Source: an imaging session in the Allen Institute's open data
# Deep visual cortex identifies every picture, but the mouse answers only some

In one hour, a mouse was shown 289 changes of picture that it could have reported for a drop of water. It reported 106. Its failures were far from random: it answered two thirds of the changes to one picture and only 2 of 34 changes to another. Yet a small patch of excitatory neurons deep in its primary visual cortex identified the new picture within a quarter of a second on all 289 occasions. The most neglected picture drove these cells about as strongly as the favourite.

What did alter the cells was the animal's own state. When it stopped running to drink, their responses fell by nearly half, more than repetition or an hour of work took from them. This circuit kept a steady account of which picture was present, and behaviour set how loudly it was given.

## The circuit and the experiment

Primary visual cortex receives signals from the eye by way of the thalamus. Its excitatory neurons each respond to particular patterns in a small part of the visual field, under the control of local inhibitory cells. The 158 neurons described here lay 375 micrometres below the surface. That is probably upper layer 5, a main source of output to other cortical areas and to structures that guide movement, though deep layer 4 cannot be excluded. They carried the calcium indicator GCaMP6f, which brightens when a cell fires, and were imaged 31 times a second. The neuropil around them, a mesh of axons and dendrites, gave a second, pooled signal, whose spill into each cell was subtracted.

The mouse, a four-month-old female, was head-fixed on a running disc. One of eight natural photographs flashed for 250 ms every 750 ms, repeating until another replaced it. A lick 150 to 750 ms after the change earned water and counted as a hit. About one flash in twenty was omitted. Five minutes of grey screen came before and after the task, and ten showings of a 30-second film ended the session.

The mouse had been trained on other pictures and had met these eight in only two earlier sessions. It ran for 91% of the task, at a median 21 cm/s. It answered only 2 of 41 sham changes, though premature licks cut short 191 of its 526 trials. The pictures are called A to H here, from most to least often answered. All measurements come from this one session; other work and guesses are marked as such.

## 1. A dozen or so cells stand for each picture

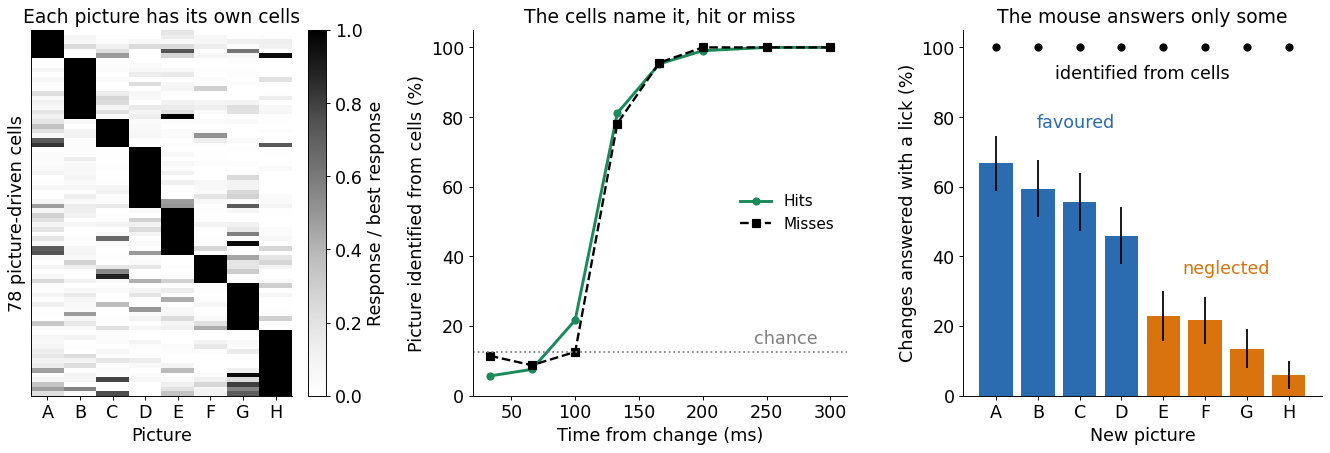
Half the neurons, 78 of 158, responded reliably to at least one picture with a fluorescence rise of 5% or more. None did so when flash times were scrambled. Strong responses shaded into weak ones, with 55 cells reaching 10% and 109 reaching 3%. The 78 picture-driven cells were very selective: 46 responded to one picture, 22 to two, and none to more than four. Each picture recruited 9 to 19 cells, and its five strongest cells supplied roughly 35 to 60% of the summed response.

These small groups were dependable. A simple weighted vote of the cells, tested on stretches of the session it had not learned from, named the picture on 99.3% of 4,603 flashes, where chance is one in eight. It was right on about 80% of changes by 130 ms, 95% by 170 ms and all of them by 250 ms. Hits and misses followed the same time course. Forty cells drawn at random were enough for 92%. The information was there, whether or not the mouse read it this way.

Sparse responses to natural pictures are a standard finding, and have been described in the upper layers during this task (Garrett et al., 2020, eLife). They probably arise because a photograph seldom places the right pattern in a cell's receptive field, and inhibition keeps poorer matches below firing threshold.

## 2. The mouse's preferences show more clearly in its legs than in these cells

The mouse answered 57% of changes to four favoured pictures and 16% of changes to four neglected ones. Single pictures ranged from 67% to 6%, and the pattern held between the two halves of the session (correlation 0.96). Favoured pictures also drew about three times as many needless licks when they merely repeated.

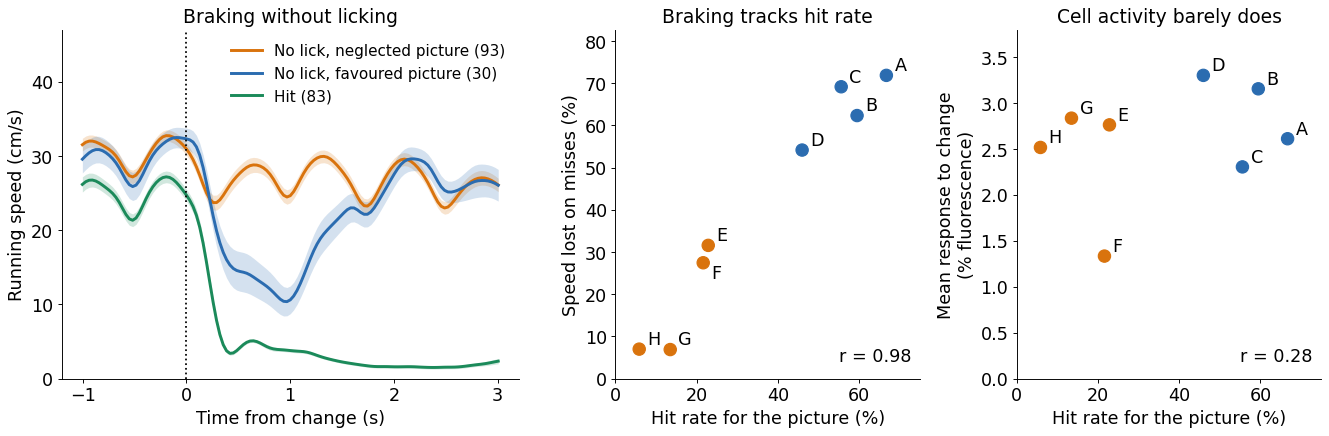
The mouse ran in time with the screen, slowing by about 15% at each flash, and even when an expected flash was omitted. Deeper braking revealed two kinds of miss. Take the changes at which the mouse was running briskly and then did not lick at all for three seconds. If the new picture was a favoured one, it still cut its speed by more than half on 20 of 30 occasions. If the picture was a neglected one, it did so on only 10 of 93, close to the 7% seen for ordinary repeats.

Across the eight pictures, the speed lost on misses tracked the hit rate closely (correlation 0.98). That figure includes misses on which the mouse stopped and licked too late. Without them the correlation is about 0.8, and only three changes to picture A remain.

The extra braking for favoured pictures began about 160 to 190 ms after the change, or about 260 ms when no lick followed. That is after the cortical pattern became readable and well before the typical lick at 550 ms. Many misses of favoured pictures were therefore probably changes that the mouse noticed but did not answer in time. It was running faster before misses than before hits, 29 against 23 cm/s, and may sometimes have been going too fast to stop and lick.

The imaged cells gave little hint of the ranking. Picture H, answered 6% of the time, recruited 17 cells and raised average fluorescence by 2.5%. Picture A, answered 67% of the time, recruited 15 and raised it by 2.6%. In the neuropil, however, H was the weakest picture, about a quarter below A. Response size correlated with hit rate at 0.28 in the cells and 0.50 in the neuropil, and eight pictures are too few to establish or exclude a link.

Some evidence does link the cells to the choice. Favoured pictures evoked about 20% more activity on average, although one weak picture accounted for most of that. For a given picture, the first 250 ms of the response was 10% larger on hits than on misses (standard error 4%), even allowing for prior speed and pupil size. Counting only discrete calcium events, which favours bursts of firing, it was about 35% larger. Misses came with a weaker signal, but never one that named the wrong picture.

Uneven detection of pictures is known in this task, and a model with synapses that weaken with use partly reproduces it (Hu et al., 2021, PLoS Computational Biology). My guess is that the circuits which trigger stopping and licking do not compare picture identities. They may instead respond to a surge of activity pooled over much more of the visual field than this patch covers. After so little experience, they may also still weight the pictures unequally. Either would let a perfectly distinct local pattern go unused.

## 3. The cells tire with repetition, though perhaps less than the tissue around them

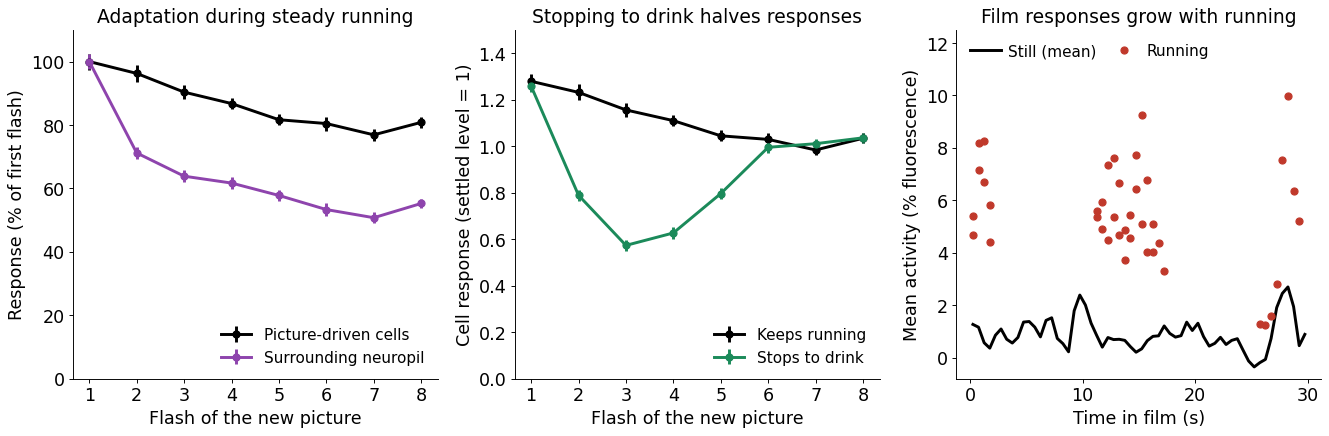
Adaptation is clearest in the 88 changes through which the mouse kept running, mostly misses of neglected pictures. The neuropil response dropped at once, to 71% of its first value on the second flash, and settled at 53%. The picture-driven cell bodies kept 96% on the second flash and slid to 79% over about four seconds.

The very strongest responses seemed to last best. Weak responses, of 2 to 5% in fluorescence, kept about 70% of their size, and those between 5 and 40% kept about 80%. The nine or so above 40% kept about 95%, even when strength and adaptation were measured on separate trials, though a saturating indicator could hide some of their decline. Of the 78 picture-driven cells, 33 weakened reliably and 9 strengthened.

An omitted flash also separated cells from neuropil. After the longer pause, the neuropil's next response was 34% larger than usual, while that of the picture-driven cells was only 3% larger. During the omission itself the population fell quiet. Only two or three cells showed a reliable rise, each under 4%.

The cell figures depend on how calcium is translated into firing. They allow for fluorescence left over from the previous flash, at a decay rate checked during omissions. Counting only the rise above that leftover puts the settled response at 66% and the gain after an omission at 17%, and nearly erases the difference between weak and strong responses. Counting only discrete calcium events puts the settled response near 40%. That the cells adapt is certain, but their advantage over the neuropil is less secure.

A plausible mechanism is that a new picture briefly excites many weakly matched inputs, which then depress, while well-matched cells keep firing with help from similarly tuned neighbours. The fading activity would signal that something has changed, and the persistent part would signal what is there. The two jobs are not neatly divided between neuropil and cells, since the neuropil alone named the picture on 96% of flashes.

## 4. Stopping turns the circuit down

After a hit the mouse stood and drank while the new picture went on flashing. On the third and fourth flashes, responses were only 54% of those at the same point after misses, when it was running (95% interval 50 to 58%). The drop occurred for all eight pictures and in 54 of 55 well-driven cells. It was gone by the sixth flash, as the mouse set off again. Averaged over all trials, this dip could easily be mistaken for adaptation.

On those two flashes the eye stayed open and pupil diameter differed by less than 1%. Allowing for gaze and brain movement left the drop intact, and the resting brightness of unresponsive cells did not change. Water was not required, since unrewarded stops with licking reduced responses nearly as much. The picture could still be read from the cells on 93% of flashes during drinking.

Stopping and licking almost always went together in the task, but the exceptions point to stopping. On 116 flashes when the mouse was running just after a stray lick, responses kept 98% of their usual size. Brief stops without licking brought little reduction, but on the 11 flashes when it had already been standing and did not lick, responses were about halved. The effect may therefore take a second or so to develop. In the film, too, licking while standing still did not lower activity, but running had a very large effect.

The mouse stood still for most of the film, apart from four bouts of running that totalled about 20 seconds. During them, mean activity was about six times that evoked by the same scenes at rest, ranging from 4.6 to 9.3 times across bouts. Largely the same cells were active at the same moments. Running added 4.4 percentage points of fluorescence during the film but only 0.3 in front of a grey screen, so it mainly amplified visual input. The sample is small, and arousal probably contributed. The pupil was wider in the few moments of running when it could be tracked, and even small fidgets on the disc came with twice the resting activity.

Locomotion is known to boost visual responses in the upper layers while doing little to excitatory cells in darkness (Pakan et al., 2016, eLife). Neuromodulators acting on thalamus and cortex, along with shifts in local inhibition, are the likely cause. The notable point here is the speed: in an alert, working animal, the gain fell and recovered within about four seconds of a hit.

## 5. A few cells build up, and six fire in the gaps

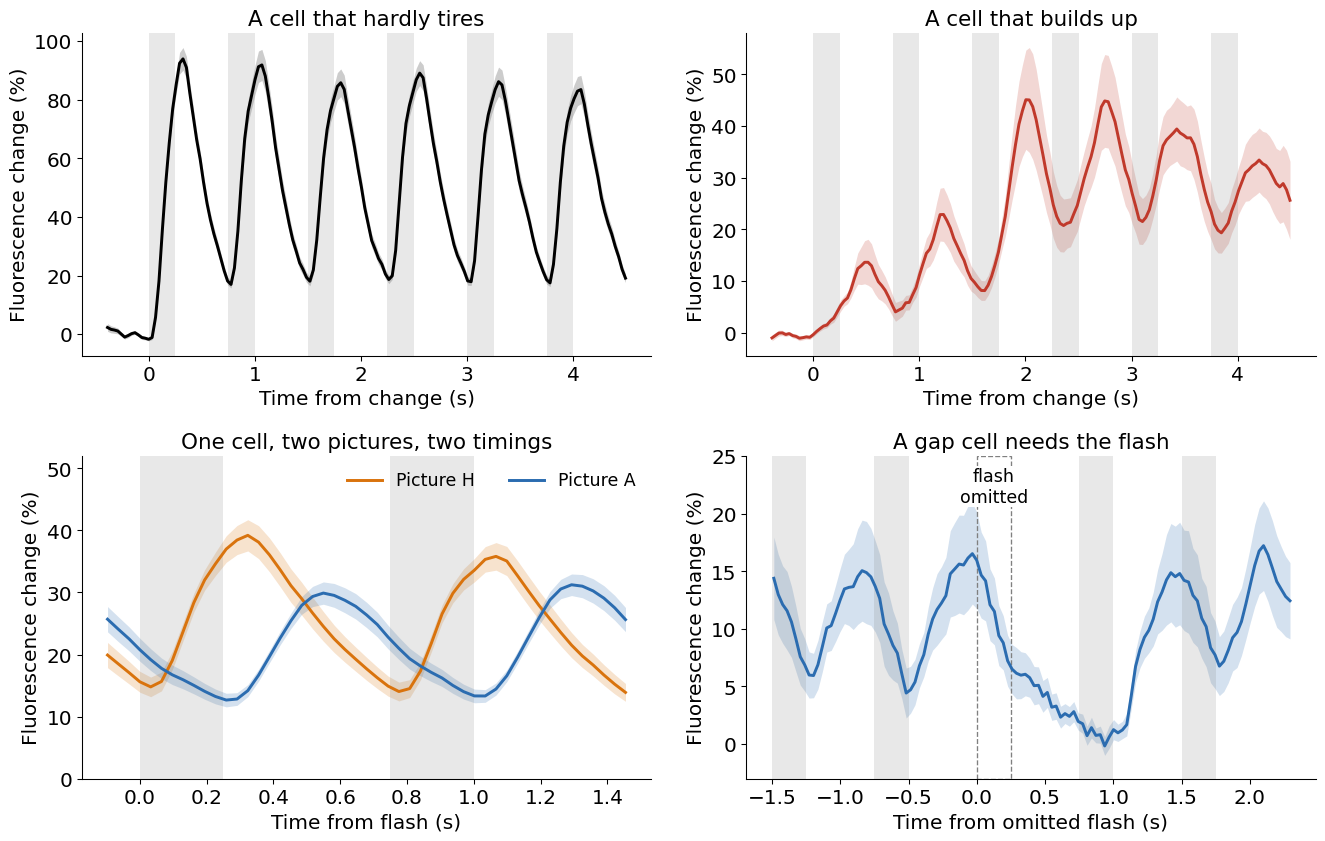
The upper left panel shows one of the strongest cells, which reaches almost the same peak on each flash of its picture. The cell beside it behaves in the opposite way to a change detector. It responded weakly when picture G first appeared, and its mean fluorescence climbed from 8% on the first flash to 29% on the third and fourth. It grew on 28 of 35 changes. Another cell doubled its fluorescence over repeats of picture H, growing on 28 of 30, though partly through leftover calcium. The mouse mostly ran straight through both pictures, so stopping is an unlikely explanation.

Such sensitisation is known in layer 2/3, where it depends on the balance between different classes of inhibitory neuron (Heintz et al., 2022, Nature Communications). These deeper cells may likewise be escaping from inhibition that tires faster than their excitation.

Six cells fired in the grey interval after particular pictures, peaking 0.5 to 0.7 seconds after flash onset. One switched its timing with the picture. It peaked at 0.32 seconds for picture H, like an ordinary cell, but at just over 0.5 seconds for picture A, rising only once that picture had vanished.

Activity that climbs just before the next flash can look like anticipation, and VIP inhibitory neurons do ramp up when an expected familiar picture is omitted (Garrett et al., 2020). These six cells did the reverse. When a flash was omitted, their firing in the following gap disappeared almost entirely, and the example cell resumed only after the next real flash. They are probably responding to the picture's disappearance, through rebound from inhibition or because the return to grey supplies the contrast they prefer.

## 6. The code holds for the hour

The population did not habituate to these fairly new pictures. During running, its settled response in the four quarters of the task was 98, 100, 98 and 104% of the session average, even as the pupil widened by 15%. Of the 78 picture-driven cells, 68 preferred the same picture in the first and last quarters. A vote learned in the first 15 minutes named 98.9% of flashes in the last 15.

Individual cells seemed less stable: 33 grew reliably stronger and 21 weaker, some more than twofold. It is tempting to call this learning. However, cells that gained response also tended to gain resting brightness (rank correlation 0.46), and the tissue slid steadily sideways under the microscope throughout. Slow movement of cells into and out of focus probably explains a good part of it. The stable preferences suggest that any rapid retuning to these pictures had already happened, or was too slow to see in an hour.

## 7. Most cells that barely answer the pictures respond to the film

Eighty cells fell short of a reliable 5% response at picture onset, but most were not indifferent. About two thirds had a faint, repeatable preference for one picture, typically a rise of 1 to 2%, and together they named the picture on about 60% of flashes. Some of this may be light from neurons just out of focus.

Seven of the eighty carried late or slow picture-dependent activity. Another 44 responded reliably to particular moments in the film, with a median peak of 14% in fluorescence. They had not simply drifted into focus by the end, since only two of the 44 reached the response threshold for pictures in the last quarter of the task. Altogether the film drove 106 cells, against 78 for the pictures, although the mouse watched it mostly in the low-gain, stationary state. Its greater variety of scenes probably let more cells find their preferred pattern, since eight half-second moments picked at random drove only about 57.

That leaves 29 cells, 18%, with no strong response to anything shown, though more than half had a faint picture preference. They were alive and no noisier than the rest. All but one produced large calcium transients, a median of 10 in 75 minutes, compared with 94 for picture-driven cells. They were not a hidden reward population either: beyond its response to the picture, no cell in the field raised its mean fluorescence by more than 2% over the seconds after water arrived. The simplest guess is that they are selective visual neurons whose best pattern never appeared.

## What this circuit contributes

In this mouse, deep excitatory neurons supplied a fast, sparse and stable statement of which picture was on the screen. Repetition trimmed it and stopping scaled it down, but neither erased its content. The animal's errors cannot be blamed on a failure of this patch to tell the pictures apart, though a weaker first response may have contributed to some. My guess is that most arose where such signals are pooled, compared with the recent past and turned into a stop and a lick. One field of cells, observed without intervention, cannot show where that happens.

